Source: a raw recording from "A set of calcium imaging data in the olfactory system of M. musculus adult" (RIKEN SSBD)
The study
In vivo two-photon GCaMP imaging (Olympus FV1000) of the adult mouse olfactory system, covering sensory neuron cell bodies, their axon terminals in glomeruli, and mitral/tufted cell dendrites and cell bodies. The collection was made to compare activity during nasal airflow with activity during odors at several dilutions.

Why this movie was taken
It is the odor recording listed with an increased-airflow recording. Odor and dilution (amyl acetate 1:1000) are inferred from the label "Aa1000"; the structures, olfactory bulb glomeruli with mitral/tufted cell dendrites, are also inferred. GCaMP variant and stimulus times are unknown. Both panels show the same 509 x 509 µm field (1.99 µm per pixel). Left: gray fluorescence, lightly smoothed. Right: dF/F against the mean of 30-40 s, an interval not confirmed to be stimulus-free: black no change, red +30%, yellow +80%, white +150% or more, blue -25%, cyan -50%. 169 frames, 0.429 s apart, 3-frame running mean, 0.0 to 72.1 s of a 73 s recording. Motion, bleaching and detector offset are uncorrected. Single sniffs cannot be resolved; fast flicker or banding may be aliasing.

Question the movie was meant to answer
Does glomerular calcium signal change during an amyl acetate recording and, if so, where, when and in which direction?

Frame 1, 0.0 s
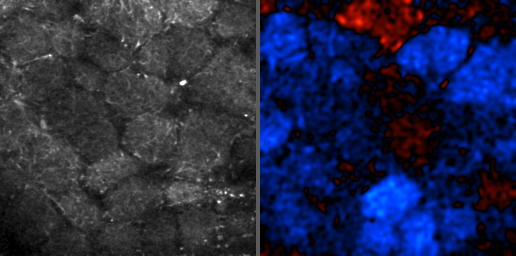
Each rounded territory here is probably a glomerulus, where axons of olfactory sensory neurons sharing one odorant receptor synapse onto the apical dendrites of mitral and tufted cells. Darker seams, where periglomerular and other juxtaglomerular cell bodies normally lie, separate neighbours about 70-150 µm across, and fine bright strands within them fit GCaMP-filled dendritic tufts. Odor drives sensory axons to release glutamate, which depolarizes the tufts and raises their calcium. Periglomerular and short-axon cells provide inhibition that can lower it. Inhaled airflow also drives this circuit, partly because sensory neurons respond to mechanical pressure, so activity need not start at zero. The recording asks which glomeruli amyl acetate, probably at 1:1000, excites or suppresses.

The bulb is already unevenly active relative to 30-40 s. One glomerulus at the upper edge averages about 10% above its later level, up to about 20% in its brightest part, and a central one is weakly above, while several others, including a cluster in the lower middle, are about 20-25% below. These differences follow glomerular outlines, which favours module-specific calcium. The increased-airflow recording of this same field opens with almost the same pattern, so it is probably a standing state of the bulb before stimulation, perhaps one with little nasal airflow. Because the reference may include driven activity, a low value could mean rest now rather than inhibition.

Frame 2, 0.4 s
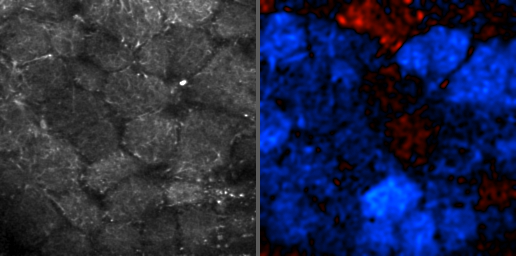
The glomeruli hold their starting pattern, with no new odor response visible over this 0.4 s. The edge glomerulus keeps its raised calcium and the central one stays weakly raised, while the lower-middle cluster and the other low glomeruli remain about 25% under their 30-40 s level. Small flecks that come and go in the weakly changed tissue between them follow no glomerular outline, so they are probably noise rather than activity of single dendrites or juxtaglomerular cells.

This steadiness says little about how sustained the activity is. The running mean makes neighbouring frames share raw data, and GCaMP typically takes hundreds of milliseconds or more to decay, so brief sniff-locked bursts in mitral and tufted cell tufts would be blended together. It is still unclear whether the low glomeruli are at rest or held down by inhibition.

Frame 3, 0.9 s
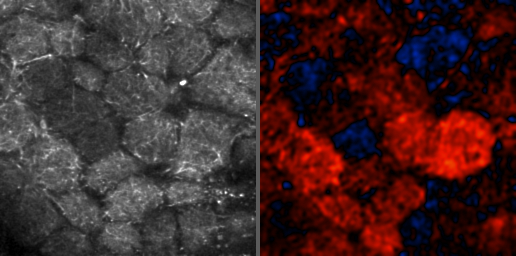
Calcium now rises in many glomeruli almost together, as expected if a shared input, probably air entering the nose, depolarizes their mitral and tufted cell tufts. The strongest riser, in the right-middle field, goes from slightly below its 30-40 s level to roughly 20-25% above it. Its central neighbour and a large glomerulus on the left also climb clearly, and their dendritic tufts brighten. Much of the lower-middle cluster goes from 20-25% below to 10-20% above, so its low state looks more like rest before this drive than lasting suppression. In the increased-airflow recording of this field the same glomeruli start to rise about 0.4 s later, so odor is probably not needed.

The upper-edge glomerulus drifts down toward its reference as the others rise, and a few glomeruli stay low. Such opposite changes argue against a uniform brightness shift, though slight focus movement could contribute. Different airflow sensitivity of the sensory neurons, response delays or lateral inhibition could explain them. The running mean blurs the onset.

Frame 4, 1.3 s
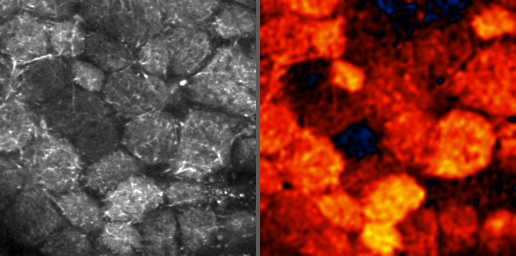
The shared input now recruits most of the field, and calcium rises steeply in glomeruli that had barely moved. Two adjoining lower-middle glomeruli overtake the earlier leader in the right-middle, reaching roughly 60-70% above reference against its 40%. A small upper-left glomerulus jumps from near reference to about 55%, while the leader's central neighbour gains only about 10 points. This reordering suggests that glomeruli differ in response latency as well as strength, probably through receptor-specific sensitivity to airflow and local inhibition, although the running mean blurs their order.

Several of the glomeruli that stayed low have returned to about reference or above, so their low state was not lasting suppression either. One dim central glomerulus remains slightly below reference, by about 5%, perhaps because it lacks effective drive or is inhibited. It sits beside strongly rising neighbours with a sharp boundary between them, which favours glomerulus-specific calcium over a focus shift. The airflow recording recruits these glomeruli in nearly the same proportions one frame later, so this spread need not reflect amyl acetate.

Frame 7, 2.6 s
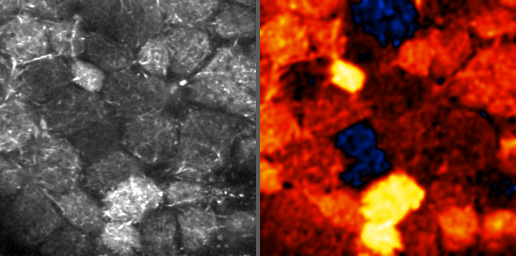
The shared response now splits into brief and sustained components. After a broad peak near 1.7 s, the right-middle leader drops from about 45% to 10% above reference by 2.6 s, and its central neighbour fades too. That is quick enough to suggest their drive ended soon after the peak, leaving GCaMP to decay. The two lower-middle glomeruli and the small upper-left one instead pass 100% by 2.1 s and are still near it at 2.6 s, so their tufts probably still receive strong input. An adjoining upper-right pair crests late, at about 40-55% at 2.1 s, and is already falling. The airflow recording shows the same brief and sustained glomeruli, so the difference probably reflects how their receptors' sensory neurons follow airflow rather than a match to amyl acetate.

Meanwhile calcium slips to about 5% below reference across a large glomerulus at the upper edge, already patchily low at 1.3 s, so the dim central one was not the only low glomerulus then. The dim one's lower neighbour also sinks, right beside the strongest responder. Lateral inhibition could explain this, but so could lost excitation or a reference containing activity.

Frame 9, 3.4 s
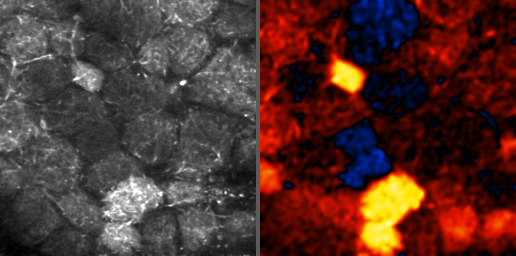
The broad part of the response is now dying away, leaving a sparse set of strongly driven glomeruli. The upper-right pair falls to about 10-20% above reference and the large glomerulus beside it loses more than half its rise. This smooth fall over 0.9 s fits GCaMP decaying after the shared drive has ended. The two lower-middle glomeruli and the small upper-left one stay near 90-95%, so their tufts probably still receive excitation, and two lower-right glomeruli decline more slowly than the field. The same three glomeruli stand out in the airflow recording of this field, so they are probably tuned to sustained airflow. In anesthetized rats, switching on deodorized nasal airflow changes the firing of about a quarter of mitral cells [PMC3027679].

Low calcium also spreads glomerulus by glomerulus. The low upper-edge territory extends weakly into tissue below it, and the dim central one and its lower neighbour deepen to about 8% under reference. Lateral inhibition from active glomeruli could cause this, but so could tonic drive fading below a reference that contains activity.

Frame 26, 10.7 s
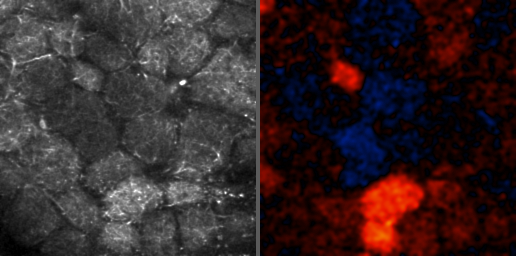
The strongest glomeruli now lose their sustained response, slowly and in parallel. The two lower-middle glomeruli and the small upper-left one fall from about 90-95% above reference to roughly 35-40% and 25%, with no second rise. Losing about two thirds over 7 s is slower than GCaMP usually decays after a brief burst, so excitation of their tufts probably continues but weakens. The airflow recording shows the same decline at nearly the same rate, so clearing amyl acetate is an unlikely cause. Adaptation of sensory neurons to steady airflow or presynaptic inhibition of their axons could do this. The two lower-right glomeruli sink almost to reference, while one of the upper-right pair lingers near 15-20% before fading.

The low upper-edge glomerulus recovers from about 8% to 2% under reference, and the dim central glomerulus's lower neighbour eases slightly, as expected if inhibition wanes with the responders. But the dim central one stays about 8% low while those responders keep declining. A uniform release from inhibition does not explain this; differences in background drive could.

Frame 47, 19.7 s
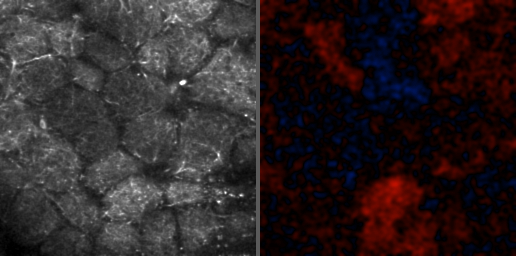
The excitation left in the strongest glomeruli keeps running down, with no new burst over these 9 s. The two lower-middle glomeruli slide from about 35-40% to 10-15% above reference. The lower one starts slightly higher and ends slightly lower, but the two trade places on the way, so they are essentially declining together. The small upper-left glomerulus fades to about 10%, barely above the tissue beside it. This decline has a time constant of about 5-8 s, too long for typical GCaMP decay alone, so weak input probably persists. The same tail occurs in the airflow recording, which favours sensory neurons adapting to continued airflow over lingering odor.

The dim central glomerulus's lower neighbour fluctuates but ends near reference, which fits inhibition lifting as the adjoining responders fade, or background drive returning. The glomerulus right of the upper-left responder wavers by only a few percent, too little to test inhibition from that responder. A patch of upper-right edge tissue dips near 12 s, then again sits about 10-15% above reference, suggesting weak ongoing drive that outlasts the main response there.

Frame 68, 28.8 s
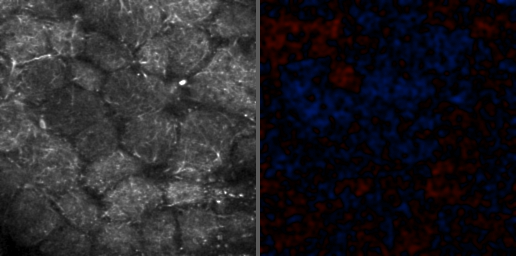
The excitation left over from the early response now runs out. The lower-middle pair slides from roughly 10-17% above reference to almost none by about 26 s, the lower glomerulus usually weaker, and stays there. This ending largely continues the preceding exponential decline, departing from it by only about 5%, so fading input or adaptation explains it without a separate shut-off. The upper-right edge tissue, after staying weakly raised to about 24 s, fades over the same seconds, as expected if both share a weakening drive.

Near 26 s calcium also sinks about 2-8% below reference in patches of the central and left bulb. A lull in background drive could explain this better than inhibition, since the strong responders are spent, but a drop this small and broad could also be focus drift. The airflow recording shows no such dip then, so it is probably spontaneous rather than part of the protocol. The small upper-left glomerulus stays about 5% above reference with a clear outline, and the broader tissue returns to about reference by 28.8 s, so some local input probably persists.

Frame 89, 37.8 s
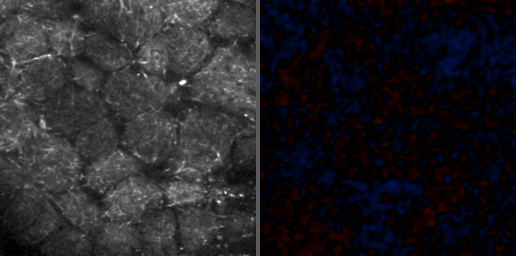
The bulb now shows only small, shifting calcium fluctuations, with no large coordinated response. At 30.0-30.9 s, the upper of the lower-middle pair and then a glomerulus right of centre rise perhaps 5-8%, then fade by 31.8 s while tissue at the bottom edge rises by about the same amount. This quick reversal and changing set of glomeruli favour fluctuating background drive over slow focus drift, probably from breathing, spontaneous sensory input or local circuits. They are only a few times the measurement noise, so single swings carry little weight. By 37.8 s the lower-middle pair is within about 3% of reference and the small upper-left glomerulus has lost its lingering excess.

From 30 s the tissue is compared largely with itself, so near-zero change is partly built in. Steady firing or inhibition throughout this interval would be hidden, and these frames cannot establish true rest.

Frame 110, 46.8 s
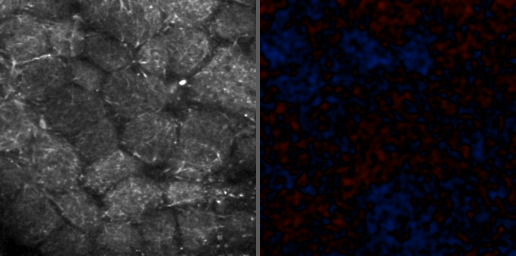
The glomeruli keep fluctuating weakly around their 30-40 s level, with no second coordinated response. One compact glomerulus beside the upper of the lower-middle pair goes from about 5% above reference at 42.1 s to 5% below at 43.8 s, while most neighbours change less. An upper-right glomerulus dips about 5% within a clear outline at 45.5 s and recovers by 46.8 s, when the two glomeruli to its left are slightly low. The upper-right corner rises about 5-10% near 41-42 s, then weakens. Swings within 1-2 s that respect glomerular borders suggest changing background input to particular tufts, probably from spontaneous sensory firing, breathing or periglomerular inhibition, rather than bleaching or focus drift alone. Each is small, at two to four times the noise.

The upper lower-middle glomerulus, a leader of the early response, is about 3-5% low, without sustained rebound. Beyond 40 s the tissue is no longer compared with itself, so this continued near-zero level shows a stable average, though not silence.

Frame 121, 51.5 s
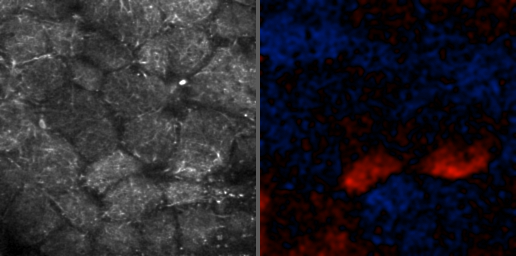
The quiet period ends as a new input reaches the bulb. Between 51.1 and 51.5 s, calcium rises about 10-15% above reference in the glomerulus just above the lower-middle pair, the one that sat low in the early response, and in the lower part of the right-middle early leader, and dendritic strands brighten there. Such a synchronized rise in separated glomeruli suggests shared excitation of their mitral and tufted cell tufts, perhaps odor arriving or a change in airflow. The rise begins at about the same scan height in both and is absent above it, so the input probably arrived partway through a line-by-line scan. The two glomeruli may therefore be only the first sampled, and the leader's partial activation need not be a tuft subcompartment.

The upper of the lower-middle pair, slightly low since about 48 s, stays about 5% under reference beside its rising neighbour. The sharp border argues against focus drift. Weaker or later input, or lateral inhibition, could explain the split. An upper-right corner glomerulus rises about 10-15% at 49.8-50.6 s and fades as these two start, so its drive was probably separate.

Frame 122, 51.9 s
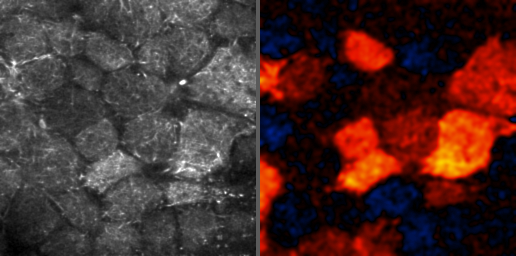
A shared input now excites many glomeruli almost together. Calcium fills the right-middle leader, reaching about 40-50% above reference, and the glomerulus just above the lower-middle pair reaches about 45%. The dim central glomerulus above that one, low through the early response, jumps to about 30%, as does a compact upper glomerulus. The large right-edge one gains 25%, and left-edge tissue joins at up to 40%.

The leader is now active from top to bottom, which fits input arriving partway through the previous scan.

The upper of the lower-middle pair stays about 5% low and the lower gains only about 10%, although both led the early response, so this is not a repeat of that pattern. In the increased-airflow recording these glomeruli are still near reference at this moment, and a different set begins to rise about 0.9 s later. Amyl acetate is therefore the likelier drive here, recruiting receptors that airflow alone barely engages. Lateral inhibition could help hold the pair down. Sharp borders argue against focus drift.

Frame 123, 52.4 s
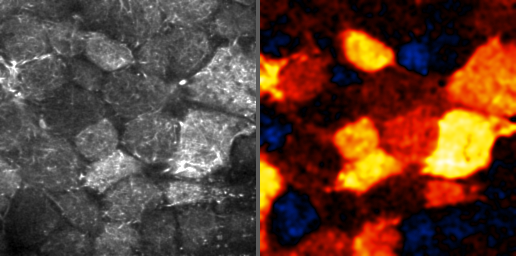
The shared excitation is still building, so mitral and tufted cell tufts gain calcium steeply across the recruited glomeruli. The right-middle leader climbs to roughly 90% above reference, well past its early peak near 45%. The glomerulus above the lower-middle pair reaches about 75-80%, the compact upper glomerulus about 70-75%, the dim central one about 60%, and left-edge tissue also brightens strongly. Their ranking barely changes, which suggests the same receptor-specific inputs are strengthening or that GCaMP is still integrating the first burst; the running mean also stretches the rise.

The upper of the lower-middle pair comes up only to about 5% above reference, while the lower one rises to about 25%, so lateral inhibition from the surging neighbour does not keep them silent; they probably get weak or late input. The clearest candidate for suppression is the glomerulus right of the compact upper responder, now about 10% low and falling, and a lower-left glomerulus slips about 5% low within a clear outline. Inhibition through local interneurons could do this, but so could lost background drive.

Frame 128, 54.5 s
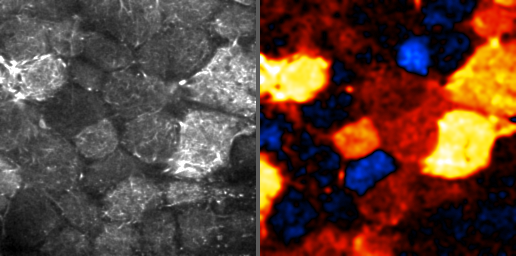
The shared excitation now splits, with some glomeruli shutting off while others strengthen. After a crest near 52.8 s, the glomerulus above the lower-middle pair drops from about 80% above reference to 10% by 53.6 s, then to about 15% below. Lost excitation and GCaMP decay could explain the fall, but the undershoot means calcium dropped below its quiet-period average, probably through delayed local inhibition or withdrawal of tonic drive. In the increased-airflow recording this same glomerulus holds near 50% at this stage, so delayed inhibition recruited by odor is an attractive explanation. The compact upper glomerulus also loses its whole response by 54.5 s, from about 100%.

Meanwhile the left glomerulus beside the bright strands climbs steadily from about 20% to 100%, suggesting slower or delayed input. The right-middle leader and right-edge glomerulus stay strongly active after peaking near 120% and 75%, while the suppressed glomerulus right of the compact responder deepens to 20-25% low and holds. Airflow raises that glomerulus too in the other recording, by about 40%, so its fall here is probably odor-linked. The ranking of responders has therefore reordered within 2 s.

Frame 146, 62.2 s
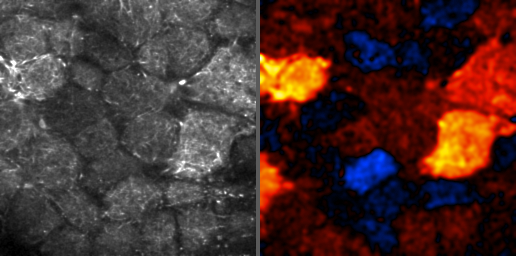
The shared excitation becomes sustained drive that weakens slowly, then partly lets go. Through 60.9 s the right-middle leader and left glomerulus stay strongly raised and the right-edge one slips from about 65% to 50%, so mitral and tufted cell tufts probably keep receiving input beyond ordinary GCaMP decay. Between 60.9 and 62.2 s the right-edge glomerulus drops to about 27%, the dim central one halves to about 10%, and the lower left-edge responder falls by about a third. This common step suggests that shared input weakened or ended about 10.5 s after onset. The increased-airflow response ends close to the same time in its own recording, so this is probably the close of a timed stimulus, here most likely the odor.

The suppressed upper glomerulus holds 20-25% low until that step, then recovers to about 5% low, as expected if stimulus-linked inhibition lifts. The glomerulus above the lower-middle pair stays about 20% low, so its suppression probably has another source or outlasts the drive. The compact upper glomerulus also undershoots by about 10% from 55 s, making post-response depression less exceptional.

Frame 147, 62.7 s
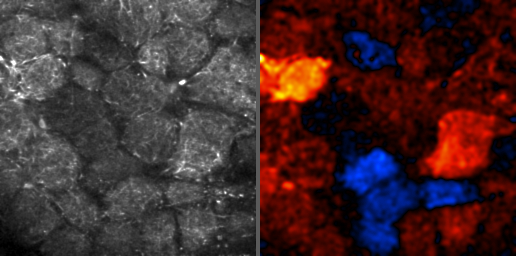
The shared drive to the responding glomeruli now collapses, turning the partial step at 62.2 s into a near-common offset. Calcium in the right-middle leader falls from about 50% to 25% above reference, the right-edge glomerulus from about 27% to 9%, and the lower left-edge responder also drops by about half. Such simultaneous loss suggests that sensory input stopped, leaving GCaMP to decay; adaptation alone would probably be more gradual. The left glomerulus beside the bright strands loses only a little and stays above 50%, so uniform dimming is unlikely. Having risen late, it may receive slower or longer-lasting input.

The suppressed glomerulus right of the compact upper one passes from low to about 10% above reference, as if released from inhibition, while the compact one stays in its undershoot. However, both members of the lower-middle pair and the glomerulus to their right deepen to roughly 10-15% low, and the one above them stays about 20% low. Lifting inhibition therefore cannot dominate everywhere; withdrawn tonic drive or delayed inhibition could explain these local lows.

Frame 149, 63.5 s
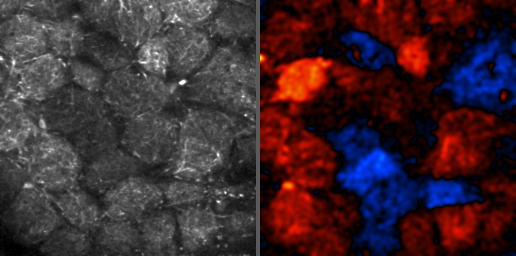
The offset now produces opposite after-effects, with some glomeruli undershooting while others rise. The right-edge glomerulus goes from about 10% above reference to 6-9% below by 63.1 s and 10-13% below by 63.5 s. GCaMP decay alone would not carry it below its quiet-period average, so delayed inhibition or withdrawn tonic drive is likely. The glomerulus right of the compact upper one, depressed through the drive, instead climbs to nearly 30% above, and a lower-left glomerulus reaches about 20%. At that one's border a compact bright profile, probably a juxtaglomerular cell body or process, has risen from about 30% to 45-50% since 62.2 s. Release from inhibition could unmask such off-responses. Some mouse juxtaglomerular cells do signal odor offset [PMC3578271].

The right-middle leader fades to about 12%. The left glomerulus falls more slowly, to roughly 40%, as its neighbouring left-edge strands lose most of their excess, so its longer-lasting input is probably waning too. The compact upper glomerulus stays about 10% low, so recovery is not general.

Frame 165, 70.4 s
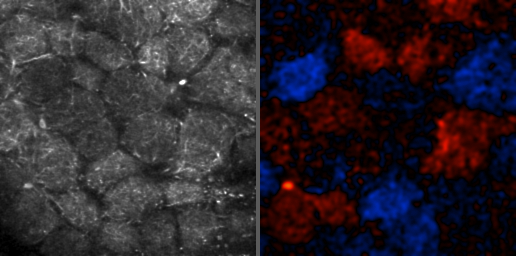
The circuit now passes from losing its drive into slow after-effects that differ by glomerulus. The long-lasting left glomerulus finally shuts off, from about 40% above reference to 5-10% by 64.8 s, then sinks to about 13% below and stays there. Like the right-edge one, its calcium stays low for seconds, so reduced tonic sensory input or persistent inhibition is more likely than indicator decay. Prior strength alone does not set this depression: the right-middle leader, active even more strongly, holds around 15% before easing at 70.4 s.

The compact upper glomerulus, an early and brief responder to this drive, climbs from about 10% low to nearly 30% high by 67 s, then wanes. Coming as the left glomerulus collapses, this suggests a rebound after released inhibition, though delayed excitation fits too. Its right neighbour instead fades from about 30% to 12%. The bright profile at the lower-left border peaks near 55% at 65 s and declines slowly. The glomerulus above the lower-middle pair recovers to near reference while the pair's upper member remains about 10% low, so suppression lifts locally rather than everywhere together.

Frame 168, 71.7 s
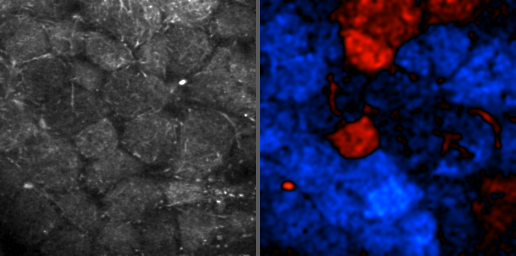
The bulb abruptly switches state, with calcium falling across most glomeruli while a few become excited. Within about 0.9 s the right-middle leader drops from just under 10% above reference to slightly below it. The two glomeruli right of the compact upper one go 12-15% low, much of the left and lower bulb sinks similarly, and the upper of the lower-middle pair deepens to about 25% low. The increased-airflow recording makes a similar broad fall at the same time, so shared airflow drive probably stopped, whatever the earlier stimulus, and the slow after-effects are not simply running down.

Against this fall, the dim central glomerulus rises from about 4% to nearly 20% above reference, its tuft standing out sharply. The compact upper glomerulus strengthens again to about 25%, with the large upper-edge one above it, favouring renewed excitation over rebound alone. These opposite changes argue against uniform dimming, but thin processes newly stand out, so a small focus shift may exaggerate the broad drop.

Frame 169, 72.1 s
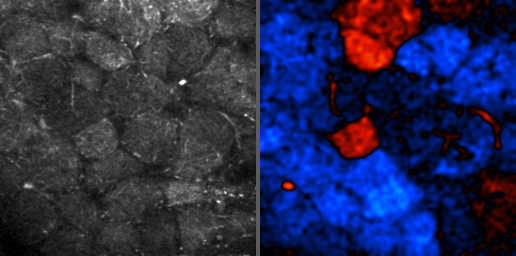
The switched state persists and sharpens slightly, with excitation and depression both deepening along glomerular borders. The compact upper glomerulus edges up to about 30% above reference and the large upper-edge one to about 15%, while the two glomeruli to the compact one's right sink to about 20-25% low. Lateral inhibition from the active pair could produce this contrast, but so could receptor-specific gain and loss of sensory input. The dim central glomerulus holds slightly above 20%, and the wider fall slows. The thin processes still stand out unchanged, so a lasting focus shift may contribute to that broad low. The increased-airflow recording ends in much the same pattern, though its compact upper and dim central glomeruli rise less than 10%, so their extra calcium here may be an after-effect of odor.

The recording ends mid-response. It shows calcium moving both ways, glomerulus by glomerulus, in two broad bouts from about 1 s and 51 s, then this late switch. The first bout and the switch recur in the airflow recording and probably mark airflow starting and stopping. The second bout recruits a set airflow alone does not reproduce, so it is the likely amyl acetate response.

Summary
In each probable glomerulus, sensory axons carrying one receptor excite mitral and tufted cell tufts, while local interneurons can inhibit them. From about 1 s, calcium rose across most of the bulb, probably as nasal airflow began. By 3.4 s strong excitation was confined mainly to the lower-middle pair and a small upper-left glomerulus, and it ran down with a time constant of 5-8 s. Small fluctuations followed until 50 s.

A second shared excitation began near 51.5 s in a different set, led by the right-middle, right-edge and left glomeruli. The compact upper glomerulus and the one above the lower-middle pair fired only briefly, then undershot. The bout collapsed at 62-63 s, leaving local undershoots and late rises. Near 71.7 s most glomeruli fell while a few rose.

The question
Largely answered. Glomerular calcium clearly changes in both directions, and the increased-airflow recording of the same field separates the causes. The first bout recurs there in the same glomeruli (pattern correlation about 0.97), with a similar decay, and so do the low starting and ending states. These are probably airflow starting, adapting and stopping, not amyl acetate.

The bout from 51.5 to about 62.5 s is the likely amyl acetate response, because airflow alone gives a different pattern in that window (correlation about 0.1-0.3). At 54.5 s the right-middle, left and left-edge glomeruli are about 90-110% above reference and the right-edge one about 65%. The glomerulus right of the compact upper one and the one above the lower-middle pair are about 22% and 13% low. The quiet frame at 46.8 s and sharp borders argue against bleaching or focus drift. Stimulus times are still inferred, and lows may be inhibition or lost drive.

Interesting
1. Two glomeruli change sign with the stimulus. At 54.5 s the one above the lower-middle pair and the one right of the compact upper responder are low here, but about 40-50% high during increased airflow. Odor-driven lateral or feedforward inhibition could override their input. Confidence is high for the difference, moderate for the cause. Test: repeat timed odor and airflow trials, imaging sensory axons and tufts together, with local GABA receptor block.

2. The first and last states resemble each other in both recordings. The upper-edge glomerulus is high while the right-edge one and the lower-middle pair are low. This is probably a low-airflow state in which most tufts lose tonic drive. Confidence is moderate. Test: record respiration and switch nasal airflow off and on.

3. At the odor offset the left glomerulus outlasted others by about 2 s, while the compact upper one rose nearly 30%, its right neighbour about 30%, and a compact profile at the lower-left border about 55%. Receptor-specific input duration or release from inhibition could explain this. Confidence is low to moderate. Test: vary pulse length and silence interneurons.

